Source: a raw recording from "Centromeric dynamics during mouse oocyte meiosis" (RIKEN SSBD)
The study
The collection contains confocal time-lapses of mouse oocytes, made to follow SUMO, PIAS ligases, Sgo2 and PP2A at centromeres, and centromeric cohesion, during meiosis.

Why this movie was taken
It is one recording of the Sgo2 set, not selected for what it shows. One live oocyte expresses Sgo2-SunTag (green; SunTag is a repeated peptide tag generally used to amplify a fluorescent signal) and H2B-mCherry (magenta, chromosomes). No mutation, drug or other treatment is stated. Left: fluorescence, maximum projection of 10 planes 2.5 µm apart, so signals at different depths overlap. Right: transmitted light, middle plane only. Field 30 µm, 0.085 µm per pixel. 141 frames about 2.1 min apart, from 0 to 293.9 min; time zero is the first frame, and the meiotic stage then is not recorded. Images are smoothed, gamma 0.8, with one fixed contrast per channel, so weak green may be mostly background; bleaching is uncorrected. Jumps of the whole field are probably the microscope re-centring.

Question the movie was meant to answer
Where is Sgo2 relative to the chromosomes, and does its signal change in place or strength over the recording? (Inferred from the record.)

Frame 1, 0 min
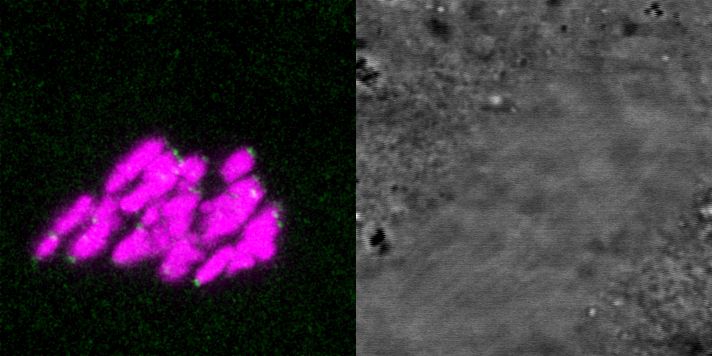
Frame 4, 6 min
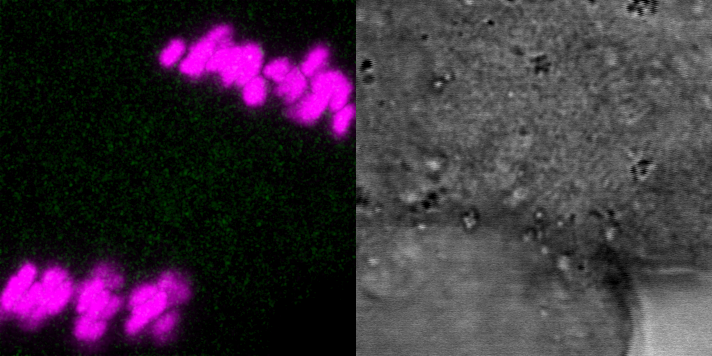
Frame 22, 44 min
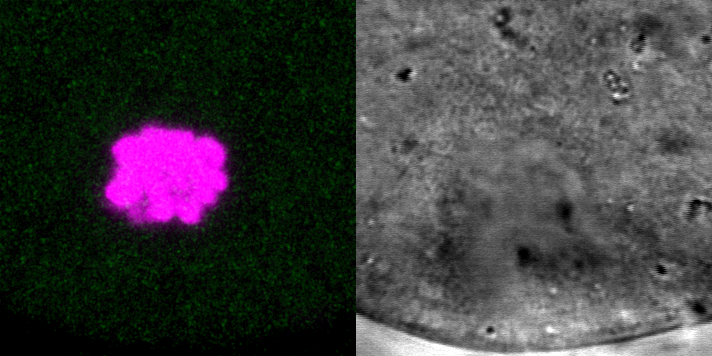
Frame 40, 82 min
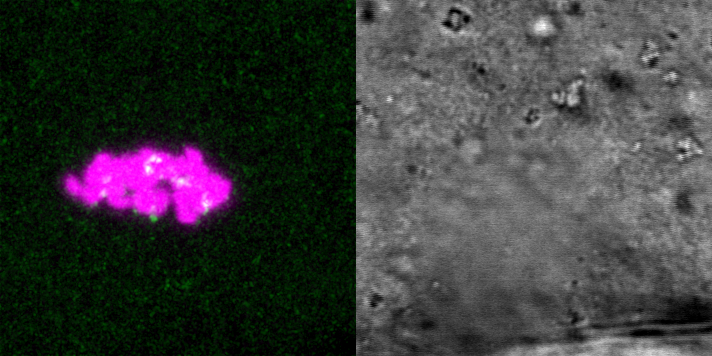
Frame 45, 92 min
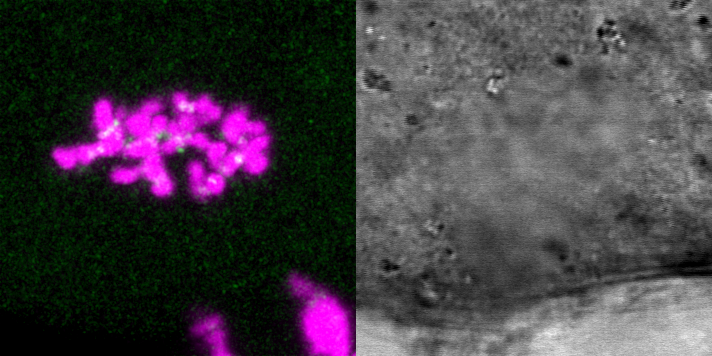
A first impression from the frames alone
The diffuse signal may be free SunTag binder, so Sgo2 could be destroyed and remade rather than released and rebound. Seen: foci vanish by 4-6 min while diffuse signal persists and later grows by about 40% (13-44 min). Foci then return at 78 min with little change in diffuse signal. The notes read this as reporter present but unbound. Established knowledge: SunTag is normally detected with a separately expressed scFv-fluorescent protein, which gives diffuse signal with no target. The record does not say how the tag is made visible. If a binder is used, diffuse signal says little about Sgo2 amount, and Sgo2 could be degraded at anaphase I and resynthesized by prometaphase II. The conclusion that recruitment rather than supply controls the return then fails, although bleaching is still an unlikely sole cause.

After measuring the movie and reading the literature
Green haze cannot tell whether Sgo2 was destroyed
In two egg cells filmed through the first division, the cohesion-protecting protein Sgo2 drops below detection on the chromosomes within minutes and returns about 65-71 minutes later, but the green haze in the cell is so much larger than the chromosome signal that it cannot show whether the protein was kept or was destroyed and remade.

What could not be tested comes first: no movie has binder alone, a directly fused reporter or a protein measurement, so the fate of Sgo2 is open.

Sgo2 guards the cohesin that joins sister chromatids through meiosis I. The first reader saw it leave centromeres at anaphase I and return, and warned that the remaining haze may be free SunTag binder, so Sgo2 could have been destroyed and remade.

The event is real. Loss is seen in 2 of 4 oocytes and return in 3 of 4. In L1, 32 foci fall to chance level by 6 min; 14 reappear at 78 min, with 90% of plateau near 107 min. L10 keeps 30-46 foci for 76 min, loses them in about 6 min and regains them at 147 min. L13 starts after loss and regains foci near 76-78 min. Steady foci before loss, and their return, exclude bleaching as sole cause. 'Absent' means below about 20-30% of the later amplitude. Maximum projection does not create the loss: the chromosomes stay visible in the same projection. It does inflate haze noise, and clipping hides weak signal.

The haze in L1 rises 41% from about 14 to 44 min and 7% around the return, as stated, within a rise that lasts all movie.

The caution stands mainly on size. In 3 of 3 movies with foci, all foci hold about 0.02-0.3% of the estimated diffuse total, under 3% with an assumed tenfold correction. Neither release nor destruction of that pool would show. Only loss of a haze made mostly of Sgo2 would, and no fall appears at anaphase in 2 of 2 movies.

One oocyte of four, L5, has haze without foci. Artificial foci at twice its haze are found, and real foci elsewhere are 3.3-6.2 times haze. But contrast is set per movie; if L5 holds more haze, normal foci could be partly missed, and unbound tagged Sgo2 is possible. L5 fits free binder; it is not a proven control.

So the haze cannot support 'recruitment rather than supply', nor destruction. Return follows chromatin opening in 2 of 2 timed oocytes, fitting M-phase re-entry and published Bub1/Mps1 dependence, but synthesis could follow the same clock. I put release and rebinding at 65%, destruction and remaking at 20%, a mixture at 15%.

Sgo2 displacement and re-recruitment in oocytes are in print (PMC12436617), and reloading in spermatocytes. I found no turnover test across this interval; the source paper could not be opened. Directly fused GFP-Sgol2 exists and could be used for one. This is a sound caution about a known event, not a new phenomenon.

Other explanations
1. Release on loss of M-phase signals and rebinding on re-entry (about 65% as main mechanism; inference). For: foci return after chromatin begins to open in 2 of 2 timed movies (L1 area rising from 67-69 min, foci at 78; L10 134-141 and 147); foci are also seen by eye in the polar body in 1 movie (L1 frames 48-56); Sgo2 placement needs Bub1/Mps1 (PMC5612927); no fall in haze at loss. Against: haze shows no fall at return either (+7%, +9%, -2%), as expected from the small pool; renewed synthesis could follow the same clock.
2. Destruction at anaphase I exit and resynthesis (about 20%; untested). For: return takes about 30 min; free binder would hide it. Against: PMC8629431 says SGOL2 does not share yeast Sgo1's anaphase II degradation by APC/C (a different division, so weak).
3. Mixed or partial turnover (about 15%; untested).
4. Bleaching or focus loss: under 2%. L10 keeps about 30-46 foci for 76 min (summed signal 11.2 to 7.3, so some decline), then loses them within about 6 min, and they return.
5. Haze as unbound tagged Sgo2 or autofluorescence: about 40% together. It is cell-bounded (outside 0.0003-0.003), but its source is not separable without an uninjected or binder-only oocyte.
6. Continued translation of injected mRNA: red cytoplasm also rises (0.0032 to 0.0127 in L1), but better optics or depth would do the same.

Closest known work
Nearest: PMC12436617 (opened): mouse oocytes; most endogenous Sgo2 displaced from pericentromeres at meiosis I exit and recruited again at high level by metaphase II. Same event. Left as new: only minute-scale timing in two oocytes and the argument that the haze is uninformative; no new biology.
PMC2652116 (opened): mouse spermatocytes, fixed; SGOL2 disappears at telophase I/early interkinesis and is reloaded in interkinesis. Differs in sex and lack of live timing.
PMC8629431 (opened): mouse oocytes; SGOL2 reported next to kinetochores from metaphase I to telophase I, longer than seen here, perhaps from detection limit; higher in pericentromere in meiosis II.
PMC5457479 (opened): directly fused GFP-Sgol2 with H2B-mCherry in live oocytes, the reporter that avoids the binder problem; in the passages read, used for meiosis I arms.
PMC5612927 (opened): Bub1/Mps1 needed for Sgo2 placement in meiosis I.
PMC8013787 (opened): APC/C degrades Sgo1 in yeast; not the oocyte I-II interval.
PMC8013791 (not available).
PMC6610143, PMC8450298 (search abstracts only): SunTag in other cells; the second states that a single-chain antibody recognises the array.

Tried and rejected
Diffuse step at loss or return as a test of release/rebinding: changes of -2% to +16% lie within drift and field moves. First injected-focus test was cut off and let foci overlap; repeated in a check. Absolute brightness between movies rejected because contrast is per movie. My earlier statement that L5 foci at half the normal amplitude would have been found is narrowed: true only as a ratio to haze. A direct photon-gain estimate for L5 was not run. A wrongly guessed paper id opened an unrelated article and was not used.

